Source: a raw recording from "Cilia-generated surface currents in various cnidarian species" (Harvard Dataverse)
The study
The authors applied a concentrated suspension of fluorescent beads to live cnidarians of many groups (corals, anemones, corallimorpharians, zoanthids, octocorals, hydrozoans, scyphozoans, cubozoans and a staurozoan) and filmed them to trace any water movement along the body surface. There are usually three specimens or colonies per species; no treatments or controls are recorded.

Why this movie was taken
It is one recording in this survey of species, showing live Stichopathes sp., colony #2. From general knowledge, this is a whip black coral, an unbranched axis bearing six-tentacled polyps. The beads are 63-75 µm; when they were applied is not recorded. It is magnified colour-camera video under red fluorescence lighting. Beads are bright dots, clumps or clouds, or discs when out of focus. Tints depend on the lighting; no tissue stain is recorded and cilia are not labelled. Orientation is unknown, and other objects may be substrate, dish or tools. The round black border is the edge of the optics. Whole-view shifts and focus or brightness changes can come from the camera or operator. Beads can also move by sinking, leftover flow or the animal's own movements, and can stick in mucus. Frames are 0.1001 s apart, 0 to 36.2 s (one in three kept, shrunk 4.5x); about 17 µm/pixel, inferred.

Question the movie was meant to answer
Do beads move along the surface of this colony, and if so where, in which direction and how fast?

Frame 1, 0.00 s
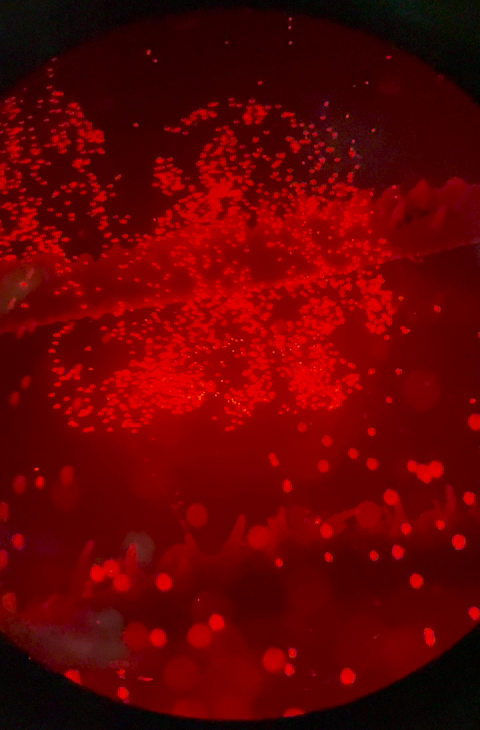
Stichopathes builds an unbranched, horny skeleton sheathed in thin living tissue, which links polyps that each bear six tentacles. In black corals generally, these tentacles contract little and catch zooplankton with stinging cells and mucus. In other anthozoans, beating epidermal cilia move water and mucus over the surface, bringing in particles, clearing sediment and thinning the boundary layer that limits gas exchange. The beads test whether this colony's surface drives such transport, since the cilia themselves are not visible.

One length of the whip crosses the field, with blunt polyp projections along one edge and a smoother opposite edge, which fits the usual concentration of polyps on one side in this genus. A second length, either another whip or a bend of the same one, holds out slender, tapering tentacles, so at least some polyps there are extended, probably in a feeding-ready posture.

Dense beads lie over and on both sides of the first length, while fewer surround the second, where many appear as large discs because they are out of focus. Beads overlapping the tissue need not be touching it. Their patchy clusters could reflect delivery, mucus or flow, and one frame cannot separate these or show ciliary transport.

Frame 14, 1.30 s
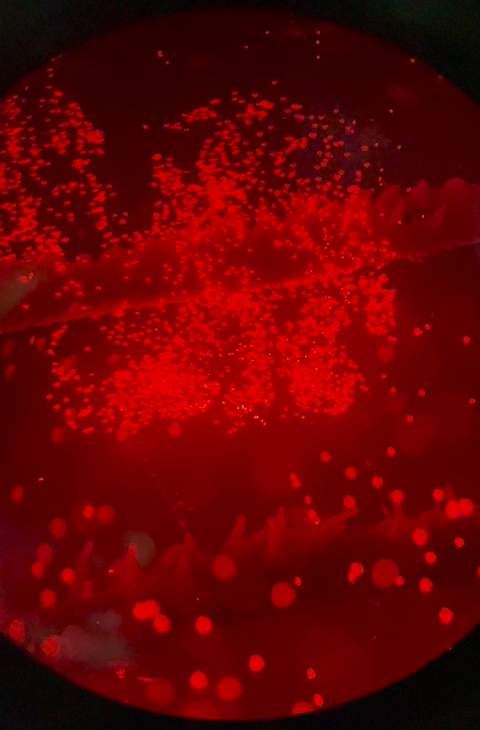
The colony is already moving beads along its own surface. On the first length, in-focus beads over the tissue travel on smooth paths that split: near the smoother edge they run downstream along the whip at about 0.08 mm/s, some faster, while beside several polyps others turn toward the polyp-bearing edge at roughly 0.03-0.1 mm/s. That turn opposes the open water, which drifts obliquely from polyp side to smoother side, so bulk flow or sliding alone does not explain it. Beating cilia are the likely cause, although none are visible; in Stichopathes they drive near-surface flow averaging 0.34 mm/s, up toward the mouths and out toward the tentacles (PMC13319206).

The water has its own signature. Loose beads drift at about 0.4-0.7 mm/s around the second length and jiggle together about 1.5 times a second, probably from vibration or sloshing, whereas beads moving on the tissue barely jiggle. This places them close against it, in mucus or slow boundary water.

Not all the dense beads off the tissue have settled: part of the polyp-side field slides 0.1-0.2 mm downstream, as leftover delivery flow would cause. The second length's tentacles hold their posture.

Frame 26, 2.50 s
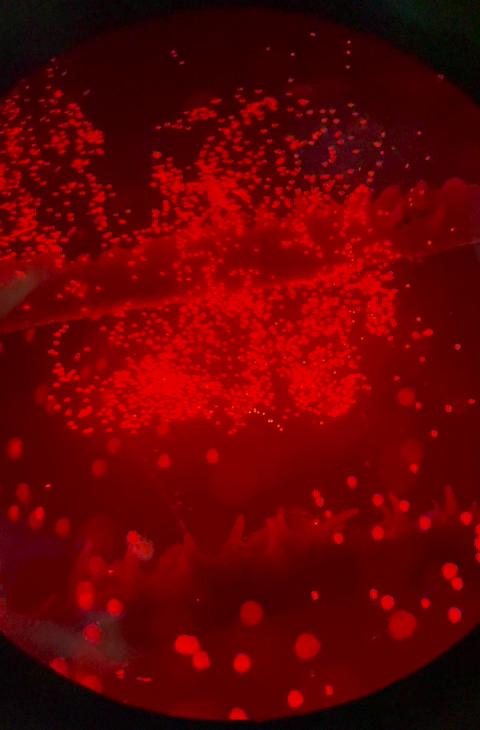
The colony keeps sorting beads over the first length into surface streams. Near the smoother edge they run along the whip at about 0.1 mm/s; farther across, beads move along the axis and then bend toward individual polyps, climbing at about 0.03 mm/s and up to about 0.15. These paths curve within a fraction of a millimetre and differ between neighbouring polyps, which a broad water current would not do. Ciliary flow organised around each polyp is the likely explanation.

Around the second length, beads drift obliquely from the tentacled side across the whip at about 0.4-0.7 mm/s without turning, jiggling with the water, so they probably pass too far above to feel the tissue. One crosses a tentacle crown and carries on; a tiny speck there stays fixed and could be caught in mucus.

Part of the polyp-side bead field still slides about 0.2 mm downstream and slightly away from the whip, driven by leftover flow. Beads beyond the smoother edge mostly rest.

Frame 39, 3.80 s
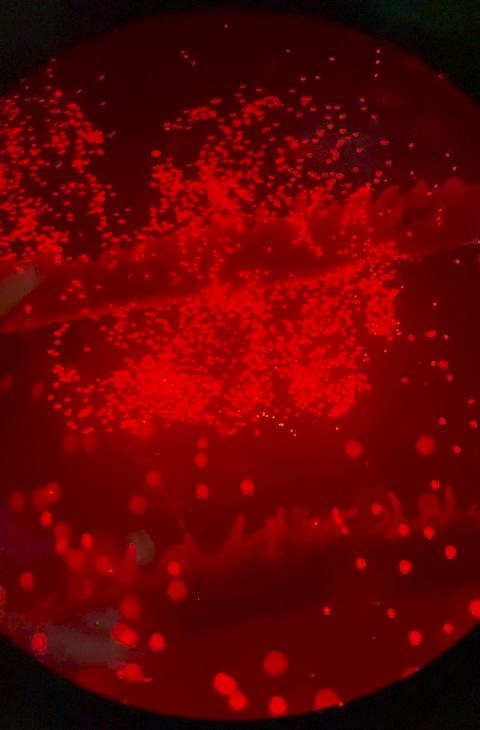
Beads carried over the first length now gather at its polyps. They line up as an oblique streak leading to one polyp, climbing toward the polyp-bearing edge at about 0.05 mm/s, and a small clump forms on the outer tip of its neighbour. Polyp-directed transport of this kind could serve feeding or move particles to a place where they can be shed; no mouth is resolved, so ingestion cannot be judged. Meanwhile beads near the smoother edge continue along the whip at about 0.08-0.2 mm/s.

Two motions are superimposed here. Loose beads and fine specks cross the same whip obliquely and faster, jiggling with the water, while the slower streams below follow the tissue. The shared oblique heading belongs to the water only.

Around the second length, beads cross at about 0.5-0.7 mm/s without turning, and the extended tentacles hold still; one bead passes a tip and carries on. The tiny speck in that crown remains fixed. A faint thread from a neighbouring tentacle tip, possibly mucus or a thin tentacle extension, also holds its place although it points upstream.

Part of the polyp-side bead field still slides about 0.1 mm; the rest of the dense field mostly rests.

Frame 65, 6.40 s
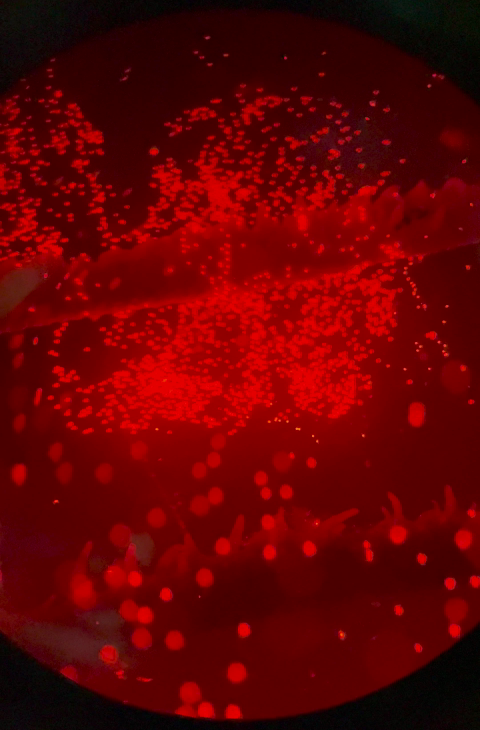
The first length's surface transport delivers beads to its polyps. The oblique streak condenses into a compact patch on one polyp because its beads climb in from the whip at about 0.04 mm/s and pile up; no tentacle shortening is needed to explain it. Near the smoother edge beads run along the whip at about 0.1 mm/s, while farther downstream others creep toward that edge and start to collect on it. Beads over this length have fallen to about half their starting number, mainly leaving by these two routes.

A loose chain of fine bright particles now lies beyond the smoother edge, moving at about 0.3 mm/s. Specks like these swept obliquely across the whip earlier, and these still jiggle with the water, so the chain is probably carried by bulk flow rather than being mucus shed by the tissue.

The polyp-side bead field has almost stopped sliding. Around the second length, beads continue obliquely at about 0.5-0.7 mm/s over tentacles that hold their posture; another tentacle comes into view upstream, but passing beads had hidden it, so extension is not certain.

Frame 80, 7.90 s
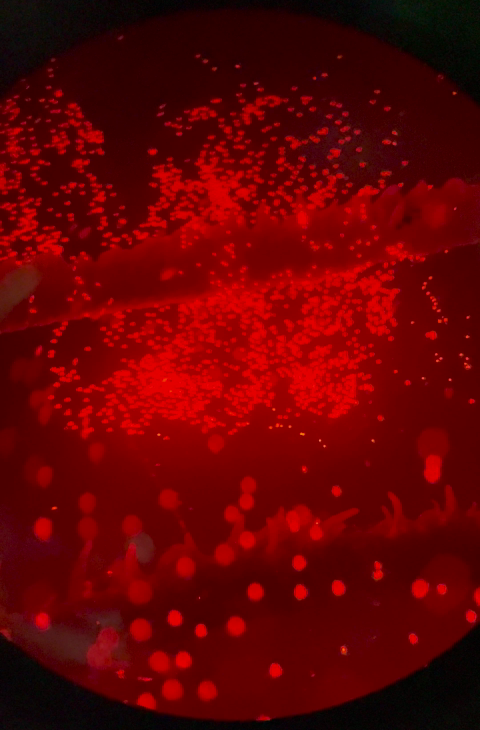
The first length keeps carrying beads in two directions at once. Near the smoother edge, a stream runs along the whip at about 0.14 mm/s and gradually converges on that edge; beside the polyps, beads still climb at about 0.03 mm/s onto the compact patch and its neighbours. Farther downstream, beads moving along the whip at about 0.06 mm/s are building a cluster on the smoother edge. In Stichopathes, flow along the polyp-free side carries particles toward the colony tip (PMC13319206), so this axial stream may be the same kind of transport, though the tip is not in view to confirm its direction.

The fine chain has pulled clear of the whip and keeps roughly its shape at about 0.3 mm/s. Neighbouring particles in one water layer would move together in this way, so mucus is not required.

Around the second length, moderately blurred beads continue obliquely at about 0.5-0.65 mm/s, and very blurred ones cross more directly at about 0.7 mm/s, so water layers differ. Its tentacles and the fixed thread hold their positions, with no visible capture or withdrawal.

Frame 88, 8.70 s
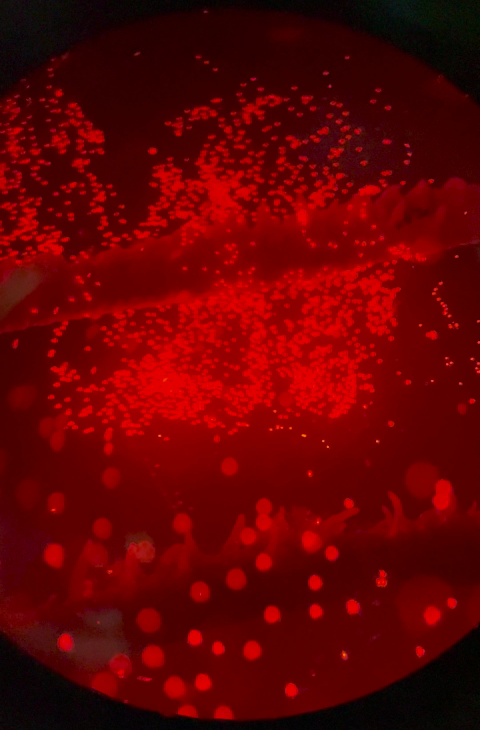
The first length's surface streams continue without a pause: beads run along its smoother side at about 0.14 mm/s and climb toward the polyps at about 0.04 mm/s. The beads are transported although the polyps make no visible stroke, which points to the epidermis, probably its cilia, rather than to muscle.

On the second length, a blurred bead crosses the fixed thread and overlaps the tip of the tentacle it runs from, at about the speed of its neighbours in open water, so neither mucus nor stinging cells held it; it probably passed above. Its arrival hides the tip, so the thread's apparently shorter base is not evidence of contraction, and neighbouring tentacles look clearer because beads left them.

The beads seem to lurch together near 8.5 s because an almost repeated video frame precedes a jump; it is not a ciliary pulse. A very blurred bead near the second length moves slightly backward along the axis at about 0.7 mm/s, in another water layer. The fine chain drifts at about 0.25-0.3 mm/s, and the settled beads beside the first length stay put.

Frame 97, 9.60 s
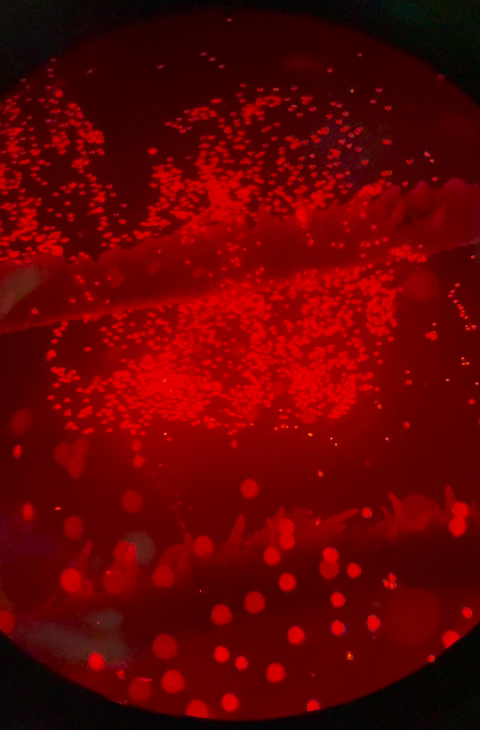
The first length goes on moving beads at its surface, along its smoother side at about 0.12 mm/s and toward its polyps at about 0.04 mm/s. Beads resting just off the tissue stay still, so transport continues where there is coral and has stopped beside it, as expected of a flow the epidermis drives.

The second length lets passing beads go. The blurred bead that covered the thread-bearing tentacle tip has moved on, leaving tip and thread in place, so the tentacle neither contracted nor caught it. A smaller, less blurred bead has just cleared another tip, also without being held.

Sharper particles near the second length creep at only about 0.1 mm/s, mainly along the axis. Drag at a boundary would slow water in this way, and weak cilia could contribute, but these paths do not follow the tissue outline as those on the first length do.

Beyond the first length's smoother edge, the fine chain keeps its shape at about 0.25 mm/s. It has left the tissue and now reports the water alone.

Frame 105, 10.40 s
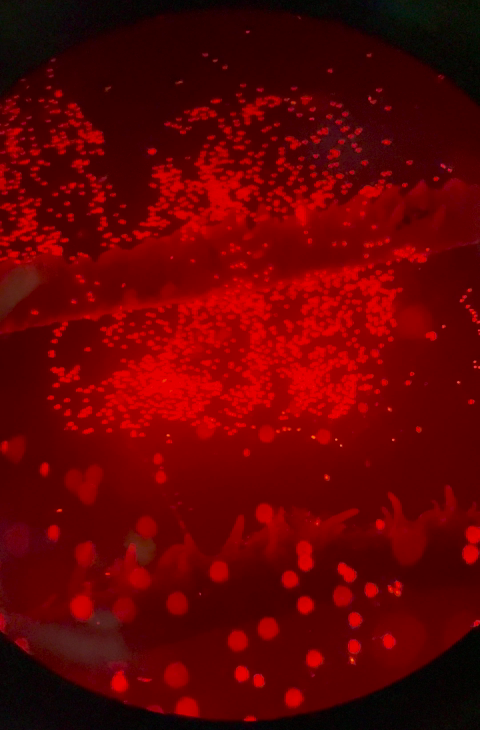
Surface transport on the first length persists, with beads moving along the smoother side at about 0.15 mm/s and climbing to the polyp holding the compact patch at about 0.05 mm/s. That patch stretches outward along the polyp as beads join it from the whip and move toward its outer end, so the polyp is being loaded without visible movement of its own.

On the second length, a strongly defocused bead slides off a crown toward the whip at about 0.6-0.7 mm/s, uncovering tentacles in unchanged posture. The bulge that seemed to hang beneath them is this bead, not a swollen polyp. A sharper bead just beyond a neighbouring tip continues without capture, and the tiny speck nearby stays fixed.

Blurred discs emerge past the margin of the settled field while the beads beneath them stay put, so water is still flowing in another layer, probably above. The fine chain, nearing the edge of view, moves at about 0.25 mm/s.

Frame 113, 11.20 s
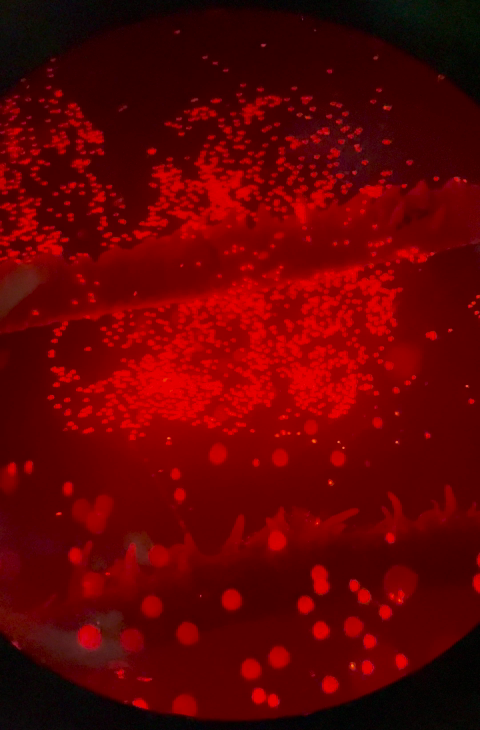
The first length is clearing beads into collection sites. Its axial stream near the smoother edge runs at about 0.19 mm/s, the clump on one polyp's outer tip is larger, and the cluster on the smoother edge has roughly doubled since about 8 s as beads arrive along the whip. Only about a third of the beads first seen over this length remain there, while the fields beside it have not thinned, so removal is specific to the living surface.

Over the second length, one blurred bead has crossed a tentacle crown and overlaps the whip, and the sharper bead that was near a tentacle tip has crossed the next crown's base more slowly. Neither stops or turns along the tissue, and the tentacles keep their posture; their heights are unknown.

The three discs leaving the settled field drift in open water while two more emerge behind them over unmoving beads. Beside the second whip, a touching pair has separated, which fits shear between depths. One bead now overlaps the fixed mucus-like thread without visibly displacing it.

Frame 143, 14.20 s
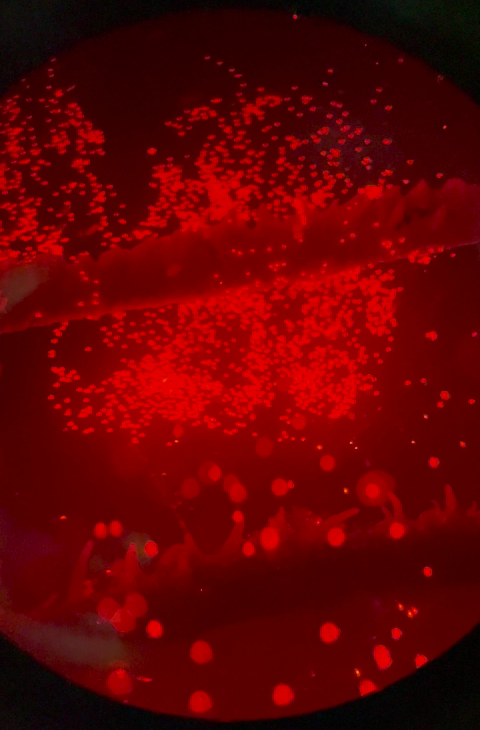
The first length shows its surface transport most clearly now that fewer beads cover it. One stream runs along the smoother side at about 0.2 mm/s. A second travels along the middle of the whip at about 0.16 mm/s and then swings sharply toward one polyp, where beads slow to about 0.04 mm/s and move outward along it. Water drifting overhead neither turns there nor slows, so the bend is set by the tissue, probably by ciliary flow around that polyp.

The second length's polyps still let beads go. Two fairly small beads reach one erect tentacle; one has crossed it, the other covers its tip, and the tentacle does not bend toward them. The three discs that left the settled field sweep over neighbouring crowns in loose formation at about 0.5-0.6 mm/s, while the fixed speck and mucus-like thread remain. A tentacle reappears upstream because discs cleared it.

A small bead among those discs moves more slowly and more along the whip, while a very blurred bead crosses at about 0.7 mm/s, slightly backward, so depth layers persist. The fine chain has left view.

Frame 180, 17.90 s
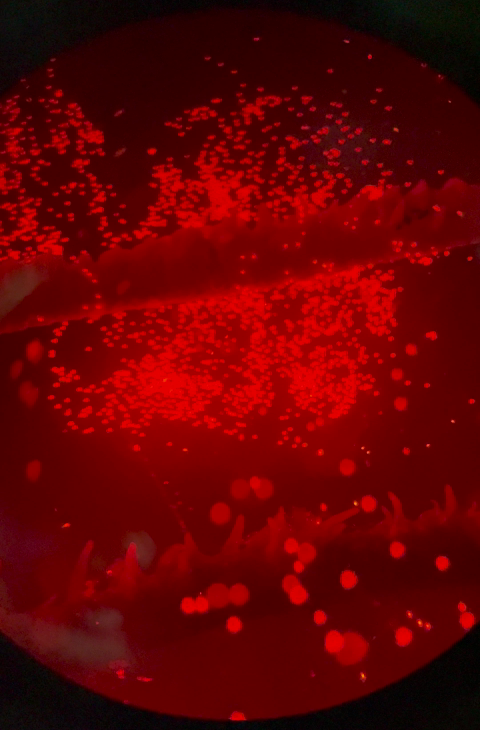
The first length's two streams keep working: about 0.2 mm/s along the smoother side, and about 0.1-0.16 mm/s along mid-whip before beads turn toward the same polyp. Successive beads take the same turn at the same place, as expected of a standing surface flow rather than of chance eddies. Farther upstream, beads that climbed to other polyps have stopped and stay lodged among the polyps. Downstream, beads still creep along the smoother edge into its cluster at about 0.06 mm/s.

On the second length, the two beads that met the erect tentacle have moved on, leaving its tip upright. A slower bead was overtaken by a blurrier pair crossing the same tentacle base, which fits shear between depths.

The mucus-like thread still points upstream, with tiny specks keeping their places along it as discs pass. Tethered mucus holding particles is somewhat more likely, though a fine tentacle extension remains possible. Fresh discs appear beside the first length's smoother edge, and a very blurred bead moves slightly backward at about 0.8 mm/s.

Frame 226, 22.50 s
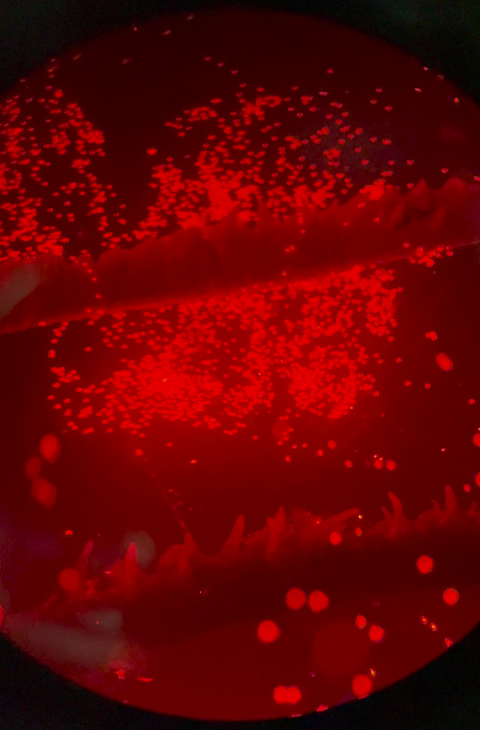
The open water is slowing, but the first length's surface stream is not. Beads around the second length have dropped to a median of about 0.35-0.45 mm/s from 0.5-0.65 earlier, as leftover flow should. Over the first length, beads still run along the smoother side at about 0.2 mm/s, faster than at the start, and along mid-whip at about 0.15 mm/s before turning to the polyp. A stream that does not decline with the water around it is probably driven by the tissue, and cilia are the likeliest engine. Only about ten beads remain over this length, so the estimate rests on few of them.

The second length's polyps hold their posture through close passes. One bead crosses a crown, and a smaller, sharper one passes a long tentacle at only about 0.19 mm/s without stopping. A bright fine speck beside that tentacle's tip creeps at about 0.06 mm/s; similar specks in open water are nearly as slow, so this is probably not capture. The crown's fixed speck and the mucus-like thread remain. A very blurred bead crosses at about 0.8 mm/s, so depth layers persist.

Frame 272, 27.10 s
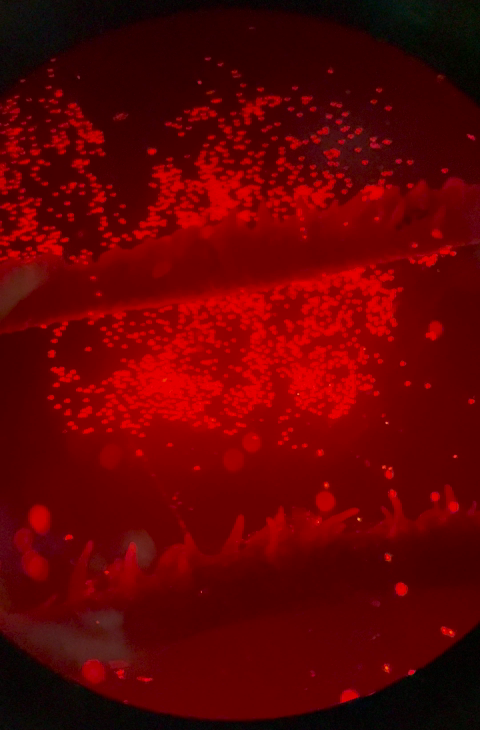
The water keeps fading, and the last few beads on the first length keep moving along its surface. Those in mid-whip travel at about 0.11 mm/s, reach the same polyp and climb it at about 0.04 mm/s, as earlier beads did; a last bead near the smoother side made about 0.15 mm/s. Beads around the second length have meanwhile fallen to a median near 0.3 mm/s. Steady pumping by epidermal cilia should persist in this way, although bead numbers are now very small.

The second length's polyps hold their posture, and a departing disc has uncovered an unchanged tentacle. Two beads overlap erect tentacles without slowing yet.

I should revise one reading: the fine speck beside the long tentacle's tip has almost stopped, at about 0.01 mm/s, while specks in open water still creep. Local retention is plausible, by mucus, stinging-cell threads or simply still water beside the tissue, but the tentacle shows no response. The settled beads remain still.

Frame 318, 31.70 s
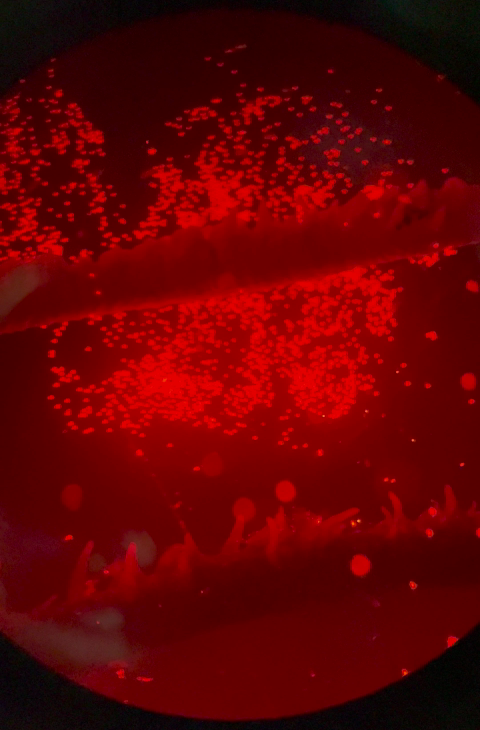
Few beads are left over the first length, so its transport is now barely sampled, but it has not reversed or stopped. The last beads from mid-whip climb toward the polyp at about 0.05 mm/s. The bead-marked streak there fades as its beads reach the polyp's outer end, so a shortened tentacle is not needed. The clumps on the polyp tips and the smoother edge persist, showing where beads ended up.

Around the second length the water keeps slowing. A disc has crossed a crown and now overlaps the whip at about 0.33 mm/s on average; another approaching an erect tentacle slowed from roughly 0.24 to 0.18 mm/s, and defocused discs moving backward along the axis made about 0.2-0.3 mm/s, so several layers are losing momentum together. The two beads overlapping erect tentacles have moved clear, so neither was caught, and the tentacles did not bend.

The fine speck beside the long tentacle's tip stays almost fixed while a small bead comes alongside at about 0.2 mm/s. That favours retention, perhaps by mucus, but the bead's depth is unknown.

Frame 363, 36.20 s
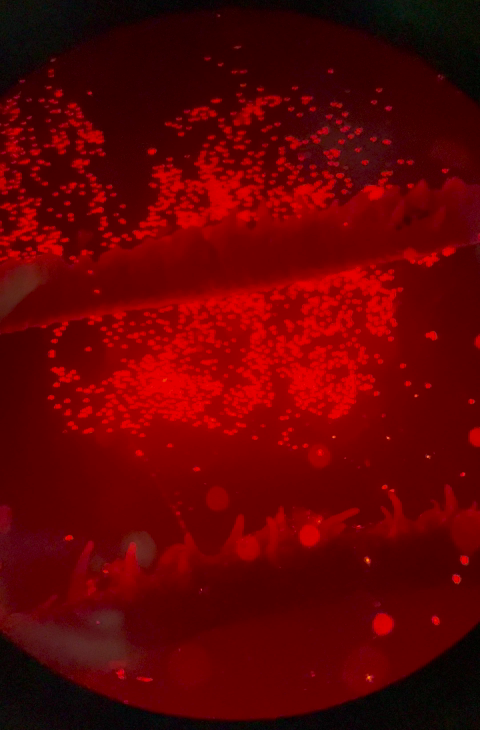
The first length ends the recording almost cleared of beads, with only about five left over it. The last ones at two polyps still inch outward at about 0.02-0.04 mm/s toward the polyps' outer ends, slowing there as earlier beads did. The clumps on the polyp tips and the smoother edge hold their beads, so particles were moved off the whip's face but not all shed.

Around the second length the water's decline is uneven. Moderately blurred beads have slowed to about 0.12-0.25 mm/s, while very blurred ones still cross at about 0.6-0.7 mm/s, slightly backward along the axis. My earlier suggestion that the layers were losing momentum together was therefore too simple: flow persists in one layer, perhaps farther from the tissue.

The second length's polyps neither stroke nor visibly catch. A bead crossing an erect tentacle has cleared its tip. The nearly fixed speck has itself begun to creep away at about 0.025 mm/s, so firm retention is less likely than still water or a loose mucus tether. Two sharper beads crept to another tentacle's tip at about 0.04 mm/s, but the tentacle does not respond and contact is unproven.

